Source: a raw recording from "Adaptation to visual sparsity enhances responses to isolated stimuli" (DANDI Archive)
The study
The authors image genetically targeted neurons of the motion-vision pathways in the optic lobe of living, head-fixed flies watching light and dark patterns. They ask how ON (brightening) and OFF (darkening) pathway neurons adapt to stimulus sparsity, that is, whether contrast changes are rare and isolated or dense.

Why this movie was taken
It is one of many recordings, from different flies and cell types, made to compare visual responses; it was not chosen for what it shows and may be uneventful. Mi1 neurons (ON-pathway medulla cells) express iGluSnFR (R19F01_iGluSnFR; brighter = more glutamate reaching the cells) in a female aged 2-7 days. One two-photon plane. Top: fluorescence, background-subtracted. Bottom: change from each pixel's clip median (grey none, white brighter, black dimmer), more heavily smoothed. The clip is the first minute (0-59.62 s, 156 frames, about 0.38 s apart, each averaging 5 raw frames) of a 15 min recording; averaging hides faster changes. Times assume 13 frames/s; the file also carries a conflicting rate of 3. Stimulus identity and timing, and scale, are not recorded. Speckle is photon noise; paired black and white edges may be tissue motion; faint stripes may be stray stimulus light. Motion and bleaching were not further corrected.

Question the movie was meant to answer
Does the glutamate signal at Mi1 neurons change during visual stimulation, and if so where, when and in which direction?

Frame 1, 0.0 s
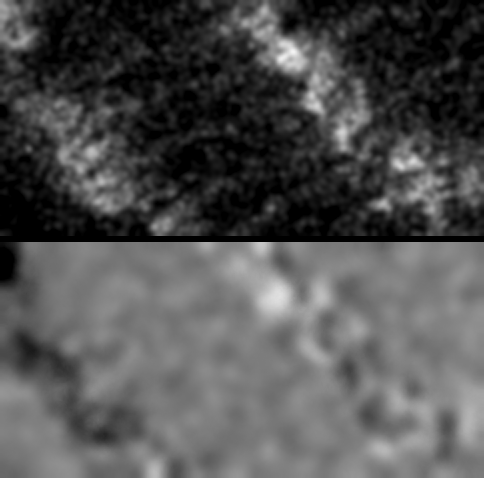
Mi1 neurons repeat once per column across the medulla, each passing ON signals from outer to inner layers and on to the T4 motion detectors. From other work, their main glutamate source is L1, which hyperpolarizes when light increases. L1 then releases less glutamate, relieving Mi1 of inhibition through the glutamate-gated chloride channel GluClα. iGluSnFR on the Mi1 membrane reports glutamate arriving outside the cell, not Mi1's own voltage, so L1-driven signal should fall with brightening and rise with darkening. The study asks how such signals adapt when contrast changes are rare or dense.

Here the sensor marks two bands of Mi1 arbors separated by a dim zone, as expected where neurites branch in some medulla layers and run thinly between them. One band breaks into clumps, probably neighbouring columns; the other is more continuous. Mi1 typically branches in M1, M5 and M9–10, but this frame does not say which layers these are.

Glutamate signal already differs between the bands: the continuous one, including its portion at the field corner, is below its clip median, while the clumped one is mixed, with one patch clearly above. Lower glutamate is one reading, but adjacent light-dark edges in the clumped band suggest tissue displacement, and stimulus state is unknown.

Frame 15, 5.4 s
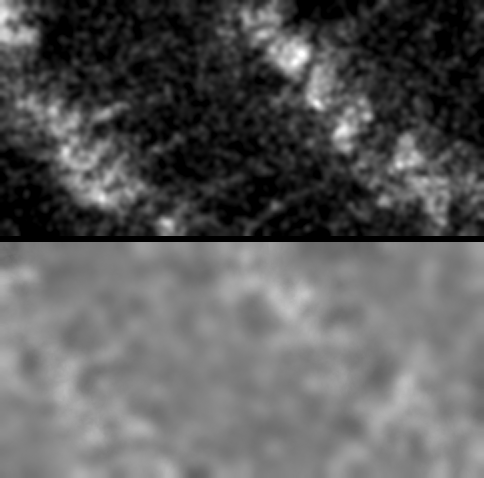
Glutamate reaching the continuous band of Mi1 arbors is low only briefly. Its starting deficit is gone by 0.4 s, and the band stays near its median until it drops by about 30% along most of its length at 4.2 s. It is still low at 4.6 s, mostly recovered by 5.0 s and back at baseline by 5.4 s. The clumped band shows no matching loss, so bleaching or a uniform drop in illumination cannot explain it.

A pause in glutamate release of somewhat under a second would fit, perhaps from L1 or, if this is the inner layer, from Mi9. Other work shows both are glutamatergic and less active after brightening, so light could cause such dips. The whole field turns grainier from 4.2 to 5.0 s, which may be stray stimulus light, though the stimulus itself is not recorded. A brief shift out of the focal plane remains possible: the band's corner portion brightens slightly at 4.6 s, whereas it dimmed at 0.0 s.

Paired edges in the clumped band suggest small movements rather than release. Faint threads crossing the dim zone are probably the Mi1 neurites linking the layers.

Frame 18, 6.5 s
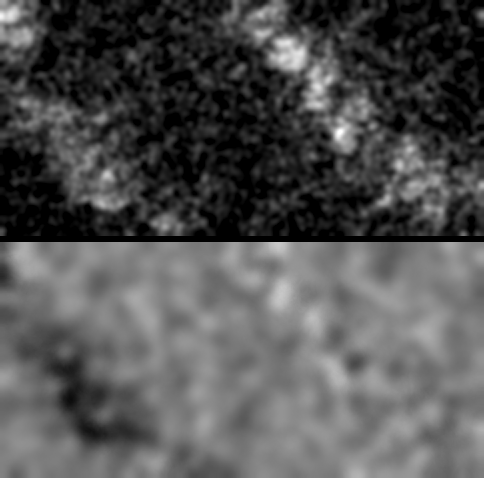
Glutamate around the continuous band of Mi1 arbors falls again, to a similar depth and about 2 s after the previous fall. The band is slightly above its median at 5.4 and 5.8 s, drops by about a quarter along most of its length by 6.2 s, and is still low at 6.5 s. The fall takes no more than about one frame. The clumped band holds slightly above its median, and the continuous band's corner portion stays near its own.

The repeat makes a real pause in release more likely. The arbors keep their outline and fade without a matching bright edge, which argues against sideways movement, though not against a focus shift. The field turns grainier during this dip, as it did from 4.2 s. If that grain is leaked stimulus light, the dips coincide with brightening, when glutamatergic L1 or Mi9 should release less. Added background alone would not spare the clumped band. The sparing probably reflects different glutamate inputs to the two layers, but the source remains a guess.

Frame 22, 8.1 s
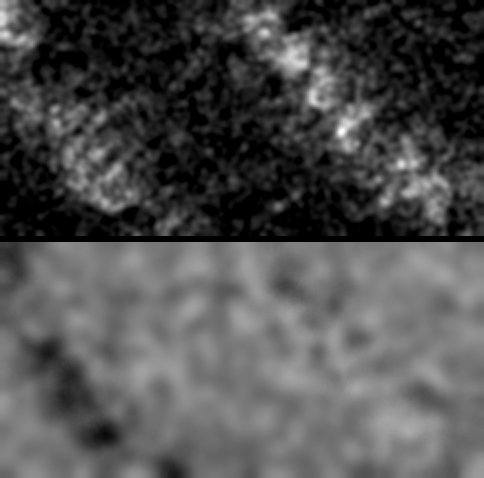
Glutamate around the continuous band of Mi1 arbors now swings both ways. The low partly lifts by 6.9 s, overshoots to clearly above the median along much of the band at 7.3 s, settles close to it by 7.7 s, and falls well below again at 8.1 s. The band's corner portion, largely spared in the last dip, joins both the rise and the new fall, so the changes probably span many columns.

A rise above baseline suggests a burst of release, not just the end of a pause. The field is smoother at 7.3 and 7.7 s and grainier during the lows. If grain is stimulus light, glutamate rises in darkness and falls in light, as expected of L1 or Mi9. The sign fits relief of Mi1 from GluClα inhibition during brightening, though Mi1's voltage is not measured.

The clumped band brightens in patches at 7.3 s but shows no matching loss at 8.1 s. A focus shift remains possible, but would have to recur in step with the grain.

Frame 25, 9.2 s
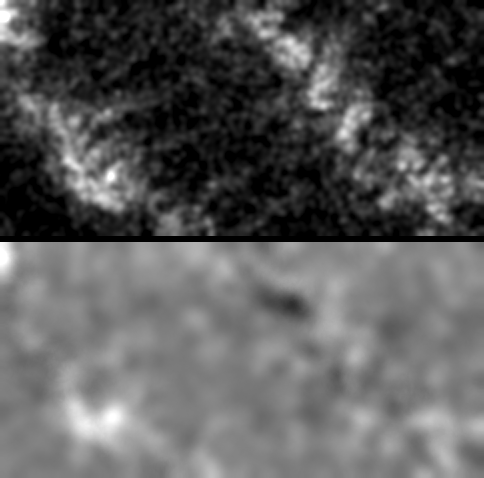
Glutamate around the continuous band of Mi1 arbors stays low for about a second, then rebounds above baseline within about one frame. The band is below its median from 8.1 to 8.8 s with no sign of recovery, so whatever suppresses release holds through this low rather than fading. By 9.2 s the corner portion and the far end of the main stretch are well above median, while the arbors between them only return to near it.

This repeats the low-then-overshoot at 7.3 s, again with grain during the low and a smoother field at the rise. It supports glutamatergic neurons that quieten in light and release in darkness, if grain marks stimulus light. A sustained low would suit Mi9 or a steady component of L1, but that is a guess. Uneven rebound may mean columns differ in input.

The clumped band shows no comparable low. Its dark patch beside brighter tissue at 9.2 s suggests slight movement, which may shape part of the rebound.

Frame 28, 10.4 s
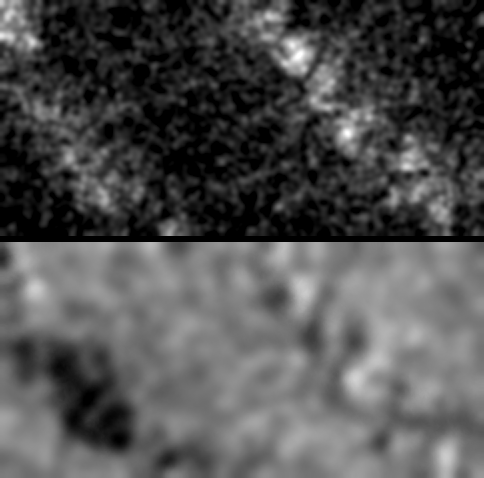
Glutamate around the continuous band of Mi1 arbors falls back from its overshoot and then drops into another deep low. The surplus at 9.2 s is gone by 9.6 s, when the band sits near its median, so the burst of release was brief. Release and clearance must rebalance within about a frame, as might happen if the presynaptic terminals give a transient rebound and then settle to a tonic rate.

At 10.0 s the far end of the band is slightly and unevenly low. By 10.4 s almost the whole main stretch is well below median, while the corner portion is mixed. The patchy start could be columns losing input at different times, or a frame average straddling one abrupt drop.

The grain rises again with this low, consistent with light quieting L1 or Mi9, though stimulus timing remains unknown. The clumped band keeps its brightness, with only paired edges suggesting slight movement, so the loss is again layer-specific. A local focus shift is not excluded.

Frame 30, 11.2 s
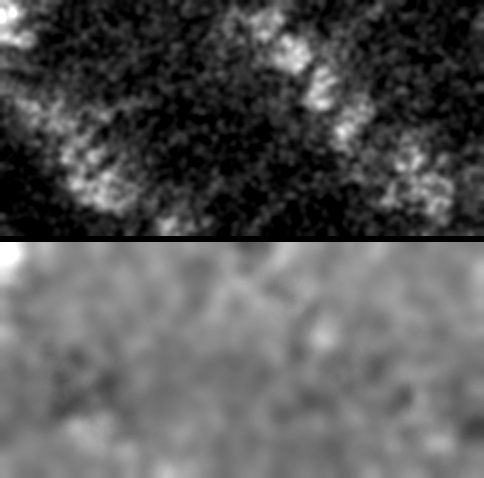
Glutamate around the continuous band of Mi1 arbors stays low through 10.8 s, then returns to near baseline by 11.2 s, so release resumes within about one frame after a low lasting at least two. At 10.8 s the deficit is deepest in the middle of the main stretch, at about 40% below median, and still runs on toward its far end. By 11.2 s only a faint deficit of about a tenth remains in the near end and middle, and the arbors stand out clearly again.

Unlike at 7.3 s, the main stretch does not overshoot in this frame: only a patch at its far end and the isolated patch beyond are slightly high. Recovery may still be under way, or the frame may straddle the switch. The corner portion's outer edge is strongly bright, but it was paired with a dark edge at 10.8 s, so movement may add to its rise.

The field becomes smoother on recovery without clearing fully, which still suits L1 or Mi9 releasing more in darkness. The clumped band shows only small local changes, one clump going from a dark edge to slightly bright, probably displacement.

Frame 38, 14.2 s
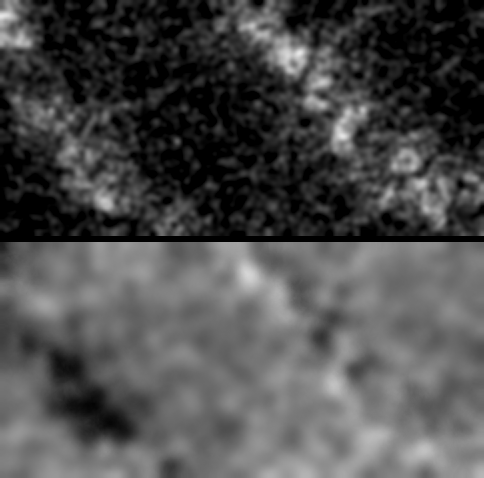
Glutamate around the continuous band of Mi1 arbors goes through another full low and recovery, then starts a new low. Recovery from the last pause finishes by 11.5 s, when the band sits slightly above median, so that overshoot was smaller and slower than at 7.3 s rather than absent. The band is about 30% low at 12.3 and 12.7 s, recovers most of the way by 13.1 s, overshoots by about 10% at 13.5 s, settles by 13.8 s, and is deeply low again at 14.2 s. A rebound above baseline has thus followed each deep low so far, as if terminals release a brief extra burst when they resume.

The lows stay as deep on repetition, giving no sign yet that the input adapts. Grain tracks them: heavy in the lows, intermediate at 13.1 s, least at 11.5, 13.5 and 13.8 s. This still suits L1 or Mi9 quietening in light, with 13.1 s possibly straddling a switch.

The corner portion brightens at 12.7 s while the main stretch stays low, which could be movement or differing column input. The clumped band again shows paired edges, probably displacement, without a matching loss.

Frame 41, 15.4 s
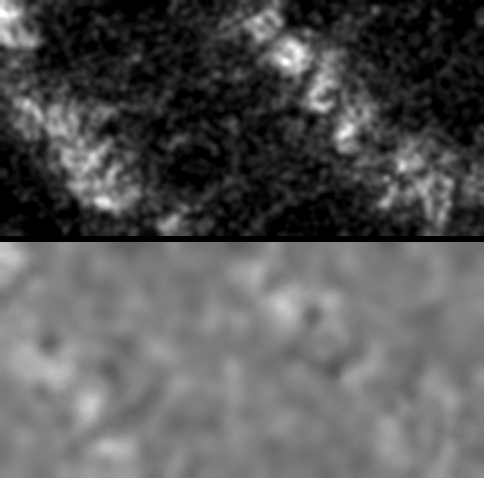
Glutamate around the continuous band of Mi1 arbors stays low through 14.6 s, returns in two steps and ends slightly above baseline. The main stretch is still deeply low at 14.6 s, keeps a shallower, patchy deficit at 15.0 s, and by 15.4 s its arbors are clearly outlined again. The corner portion follows the same course, from low to bright. The intermediate step, like that at 13.1 s, may be a frame straddling a switch in release, or presynaptic terminals recovering gradually.

Deep lows have now recurred every 2 s since 4.2 s, each lasting about a second. That regularity points to glutamatergic inputs driven by a periodic stimulus rather than to spontaneous pauses or chance focus shifts. In other flies recorded the same way the grain comes and goes at nearly the same moments, so it very probably marks the stimulus light. Grain again clears with recovery, suiting L1 or Mi9 releasing more in darkness.

The small surplus at 15.4 s follows one flank of the arbors with darker spots alongside, so displacement probably contributes. The clumped band again shows no matching loss.

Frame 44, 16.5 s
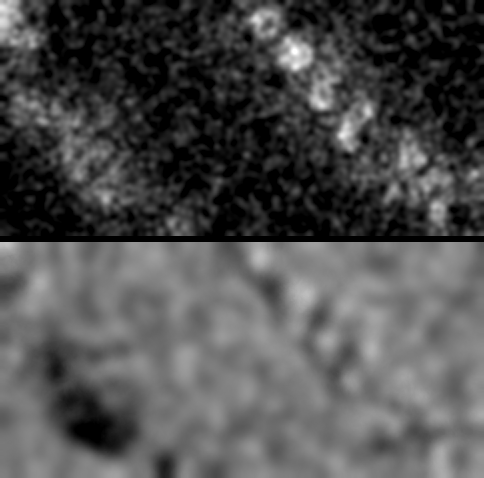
Glutamate around the continuous band of Mi1 arbors enters its next low on schedule. The band holds near or slightly above its median through 15.8 s, drops along the middle of the main stretch by 16.2 s, and is deeper and wider by 16.5 s, when the isolated patch of arbors beyond its far end has dimmed as well. This onset, about 2 s after the one near 14.2 s, strengthens the case for periodic drive, and its depth still gives no clear sign of adaptation.

Grain is intermediate at 16.2 s and heaviest at 16.5 s, so the two-step fall could be one frame straddling a switch to light rather than slow silencing of L1 or Mi9. The loss is weaker toward the corner portion, which is mixed at 16.5 s; columns there may receive different input, or movement may mask it.

The clumped band stays bright. The dark edges beside its clumps suggest a small sideways shift, which cannot account for the broad fading of the other band.

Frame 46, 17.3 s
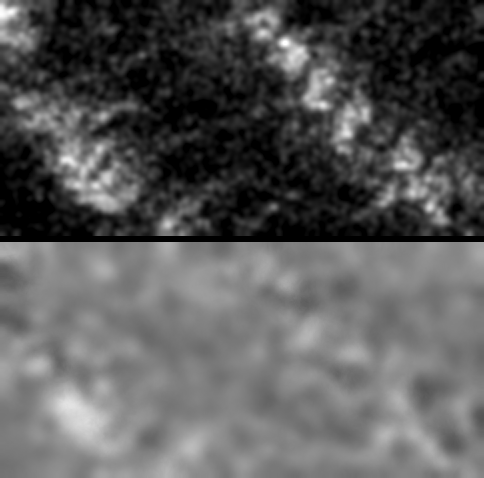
Glutamate around the continuous band of Mi1 arbors stays low through 16.9 s, then rebounds about 12% above median by 17.3 s, within about one frame. At 16.9 s the low also covers the near end of the main stretch, weakens the corner portion, and halves the signal on a thin side branch that reaches into the dim zone. That branch is slightly above its median by 17.3 s. It has faded by about a quarter to a half in each low since 4.2 s, so the pause affects Mi1 processes beyond the dense arbors.

The overshoot is strongest in the middle and far half of the main stretch, overlapping the tissue that was most depleted. The same arbors swinging both ways without a paired dark edge favours a burst of release over displacement. Presynaptic terminals may release extra glutamate after a pause, though a focus shift is not excluded.

Grain clears with the rebound, again suiting L1 or Mi9 releasing more in darkness. The corner portion returns only to its median. The clumped band shows no comparable low; its paired edges at 17.3 s suggest slight movement.

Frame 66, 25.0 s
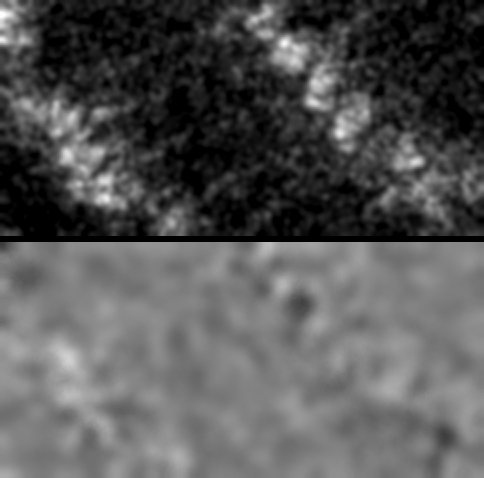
Glutamate around the continuous band of Mi1 arbors now stays near baseline. The overshoot is gone by 17.7 s, as expected if terminals settle to tonic release. If the 2 s rhythm had continued, lows would have started near 18.2, 20.2, 22.2 and 24.2 s. Instead the band as a whole never falls more than about 8% below its median. The far half of the main stretch is mildly low at 20.0 s, and small surpluses appear at 21.2 and 25.0 s.

The rhythm has therefore stopped. The heavy grain that accompanied every early low ended with it, and in other flies recorded the same way the grain also ends near 17 s. The end of the pulsed stimulus explains this far better than adaptation of L1 or Mi9: the last low was as deep as the first, and the cells then went quiet all at once.

The patches at 25.0 s sit beside darker spots, and the clumped band keeps showing paired edges, so small tissue movements may account for much of what remains.

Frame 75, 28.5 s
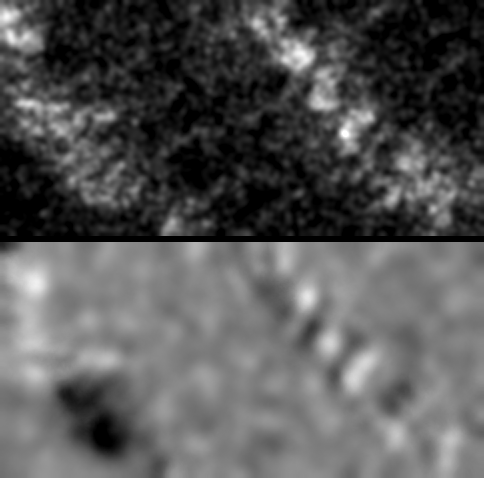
Glutamate around the continuous band of Mi1 arbors drops deeply again, but now the low travels along the band. The band fluctuates around its median through 27.3 s. At 28.1 s the end nearest the corner falls by about a third and the middle by about a fifth, while the far half is only slightly low. By 28.5 s the near end is above median and the far half has fallen by about a third. The corner portion is slightly bright throughout.

Neighbouring columns look at neighbouring points in space, so a loss that moves along the layer within about one frame suggests inputs pausing in sequence as an object or edge sweeps across the visual field. L1 or Mi9 could do this as brightening reaches each column. In other flies recorded the same way, the matching band also swings at about this time and in the same order along its length, which supports a visual cause. The heavy grain of the early lows is absent, as a small stimulus might leak less light, but its identity is a guess.

Paired edges in the clumped band show displacement at 28.5 s, which may shape some flanks. The low had already begun at 28.1 s without displacement, and a similar shift at 26.9 s produced none.

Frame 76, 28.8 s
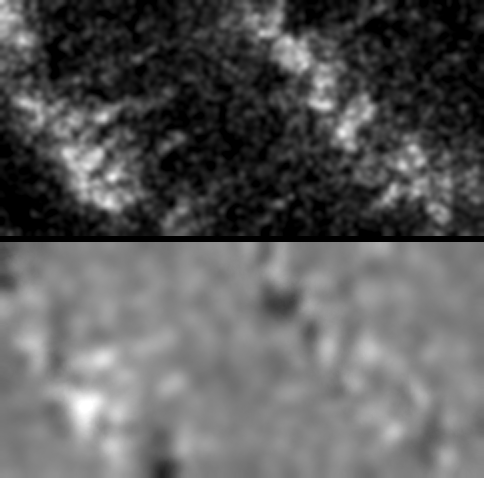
Glutamate around the depleted Mi1 arbors swings from a deep low to clearly above baseline within about one frame. The middle of the main stretch is now about a quarter above its median and the far half about 15% above, where both were depleted at 28.5 s. The thin side branch into the dim zone also brightens strongly. The isolated patch beyond the far end is about 15% low, as expected if the travelling pause is now reaching the columns there, though dark edges beside it make this less sure.

Inputs to these columns therefore probably paused and then released a brief burst, repeating the early low-then-overshoot on a local, moving scale. L1 or Mi9 could do this if a bright object passes and darkness follows, but the stimulus is not recorded. In other flies recorded the same way a rebound sweeps along the matching band at about the same moment.

The clumped band's bright edges shrink as its displacement partly reverses, so movement may add to the rebound. The clumped band itself does not swing in brightness, which makes movement a poor full explanation. The corner's outer edge, dark beside brighter tissue, is probably displaced.

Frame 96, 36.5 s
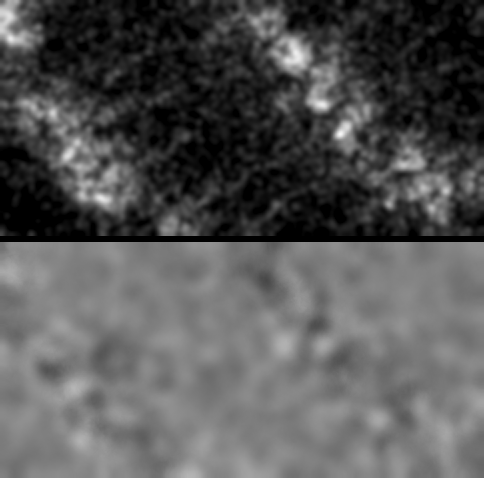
Glutamate around the continuous band of Mi1 arbors settles from its local burst back to a steady level. The last columns to respond are probably those of the isolated far patch, which rises to about a quarter above median at 29.2 s, one frame after the main stretch. By then the main stretch has already lost its surplus and sits about a tenth below median. So the rebound lasts no more than a frame or so at each place and travels the same way as the low. A bright strip along the outer flank at 30.0 s suits a small sideways shift better than new release.

The band is near its median by 31.5 s and stays there through 36.5 s with only small, mixed patches, so tonic release probably continues without strong pauses or bursts. Heavy grain is absent too. A weak, distant or absent stimulus explains this more simply than adaptation of L1 or Mi9.

At 32.7 s both bands carry paired edges, so the tissue shifted sideways, yet the continuous band did not fade broadly. This supports reading the deep lows as more than sideways movement.

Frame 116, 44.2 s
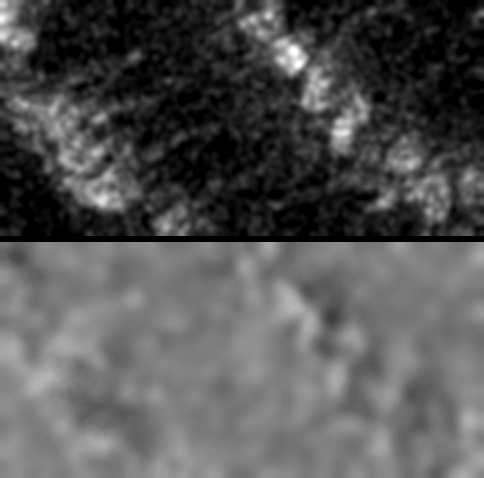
Glutamate around the continuous band of Mi1 arbors drops deeply again, in a low that sweeps from the far end toward the corner. The isolated far patch is dim at 38.5 s. At 38.8 s the far half of the main stretch falls by about a third, leaving a gap, while the far patch has rebounded well above median. At 39.2 s the low has moved to the end nearest the corner, and the far half is already about a tenth above median. By 39.6 s the near end and side branch are above median too, and the corner portion is strongly bright at 40.0 s. Each place is low for only about one frame.

This is the reverse of the order at 28.1–28.5 s. Inputs to neighbouring columns, perhaps from L1 or Mi9, probably pause and then release in turn as something crosses the visual field the other way. In other flies recorded the same way, the matching band is swept in this reverse order at about the same time. The stimulus itself is not recorded.

The clumped band shows some displacement during the sweep. At 41.5 s, however, a larger shift edges both bands without opening such a gap in the main stretch, which favours changed release. By 44.2 s the band is near its median.

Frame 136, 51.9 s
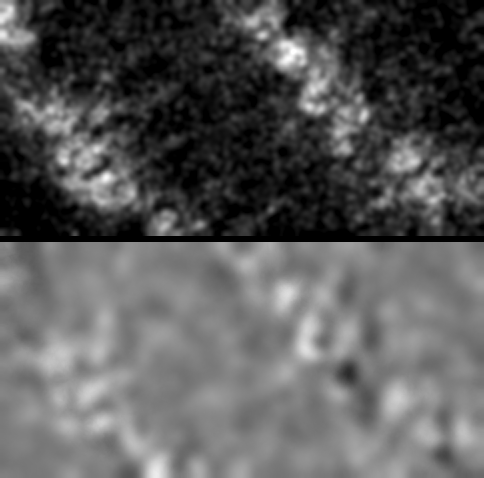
Glutamate around the continuous band of Mi1 arbors goes through another deep low and a clear rebound. At 47.7 s the far half and the isolated far patch fall by about a quarter while the near end stays slightly high. At 48.1 s the middle is low, and by 48.5 s the middle and far half are down by about a third, with the near end and corner portion reduced as well. That is nearly as deep as the early lows. At 48.8 s the middle, far half, far patch and corner portion are 15–30% above median, and by 49.2 s the band is back to baseline.

The order again runs from the far end toward the corner, so inputs to neighbouring columns, perhaps from L1 or Mi9, probably pause one after another and then release a burst. In other flies recorded the same way, the matching band is swept at about the same time and in the same order. A moving stimulus would explain this, but none is recorded.

The clumped band stays shifted by a similar, small amount from 47.7 to 48.5 s while the continuous band deepens, so sideways movement explains this poorly. At 45.4 and 51.9 s bright patches come with paired edges or brightening in the clumped band, so movement or focus probably contributes there.

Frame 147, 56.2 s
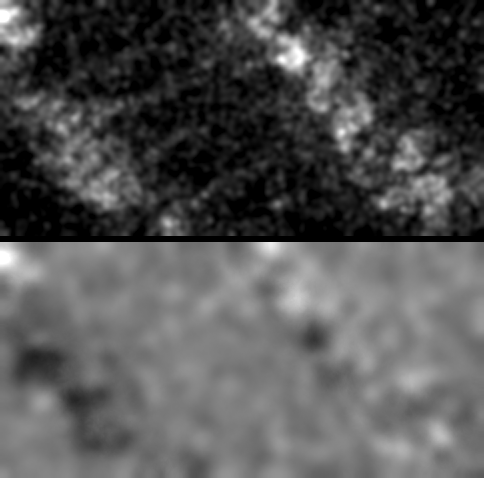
Glutamate around the continuous band of Mi1 arbors settles from its earlier surplus, then drops deeply again. The raised signal at 51.9 s has mostly gone by 52.7 s. Between 53.5 and 54.6 s the outer flank is bright, latterly with darker tissue along its inner side, which suits a small sideways shift better than new release. The band is near its median at 55.4 s and slightly above it at 55.8 s. By 56.2 s it is down by about a quarter at the end nearest the corner and by about a sixth from the middle into the far half, so the fall takes no more than about one frame.

Inputs to these columns, perhaps L1 or Mi9, have probably paused, starting most strongly at the near end as at 28.1 s. In other flies recorded the same way, the matching band also changes at about this time, which supports a visual cause over chance movement. The clumped band has no broad loss and is not displaced in this frame, so sideways movement cannot explain the low. The corner portion brightens as the main stretch fades, as at 28.1 s. Differing column inputs could do this, though a tilt or focus shift remains possible.

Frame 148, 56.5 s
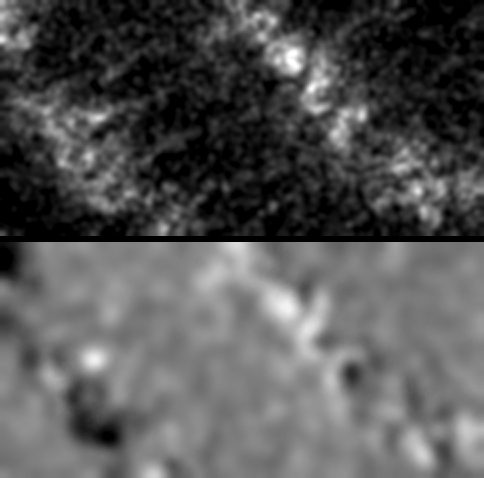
Glutamate around the continuous band of Mi1 arbors is mostly restored where it was lowest at 56.2 s, while the loss deepens in the far half. The end nearest the corner and the middle are now within about a tenth of median, with a small bright spot on the inner side, and the far half is about a fifth low. Inputs to neighbouring columns have probably paused in sequence, from the near end toward the far end as at 28.1–28.5 s, as something moving across the visual field might cause through L1 or Mi9. In three other flies recorded the same way a change sweeps along the matching band in this order at about this time.

Movement is also present. The clumped band gains bright edges on the side facing the continuous band, with dark spots mostly opposite, so its arbors have shifted that way, and the isolated far patch is displaced similarly. This shift follows the start of the low rather than preceding it, so it can shape the pattern but did not begin it.

The corner portion flips from bright to about a quarter below median within one frame. Either the pause has reached its columns or tissue has moved at the field edge; the two cannot be separated here.

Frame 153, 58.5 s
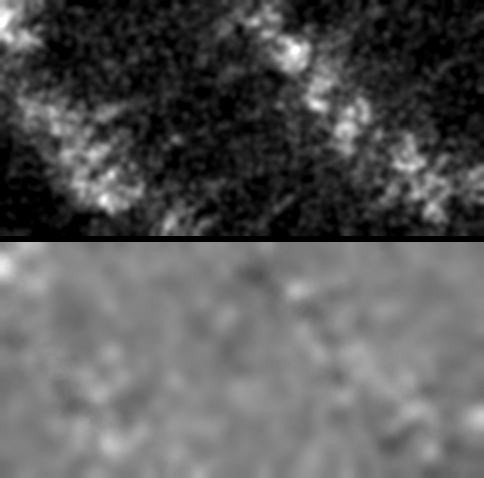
Glutamate around the continuous band of Mi1 arbors returns to near baseline and then holds steady. The far-half loss is gone by 56.9 s, when the arbors fill in again. The corner portion jumps to nearly 30% above median, and the side branch and isolated far patch are also somewhat raised, while the main stretch itself only reaches its median. A rebound burst is therefore possible in some columns, but it is not band-wide like those after the early lows.

The recovery comes as the clumped band's displacement shrinks, with little left by 57.3 s, so movement may exaggerate the swing, especially at the corner. It is unlikely to be the whole cause, because the low began before the tissue shifted. In other flies recorded the same way, the matching band also rebounds at about 56–57 s, which favours inputs such as L1 or Mi9 pausing and resuming under a shared stimulus.

From 57.7 to 58.5 s only small mixed patches remain, consistent with steady tonic glutamate.

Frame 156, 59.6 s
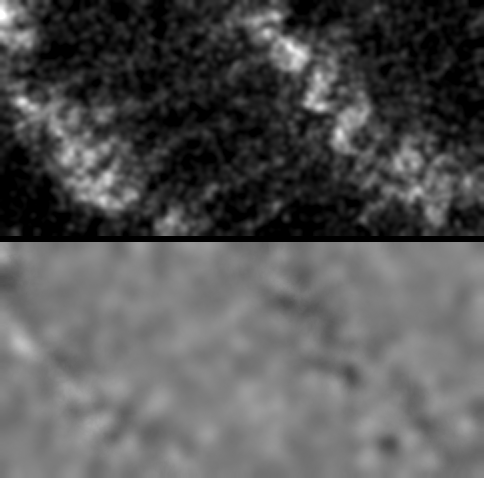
Glutamate around the continuous band of Mi1 arbors stays near baseline to the end of the clip, consistent with steady tonic release. The main stretch is patchily bright at 59.2 s, but a dark rim lies just beyond it and the surplus is mostly gone by 59.6 s, so a small tissue shift explains it better than a burst. The dark edges along the clumped band also suit slight movement.

Over the minute, glutamate at this one layer changed in two ways: band-wide lows every 2 s from 4.2 to 16.9 s, each followed by a rebound, and four brief lows near 28, 39, 48 and 56 s that moved along the band. The first set ran in step with probable stimulus light, and both sets recur at about the same times in other flies recorded the same way, so L1 or Mi9 pausing and then releasing under a visual stimulus is the likeliest cause. Stimulus identity and Mi1 voltage are missing. The early lows did not weaken from first to last, and the signal at the end resembles the quiet periods before, so this minute does not show adaptation.

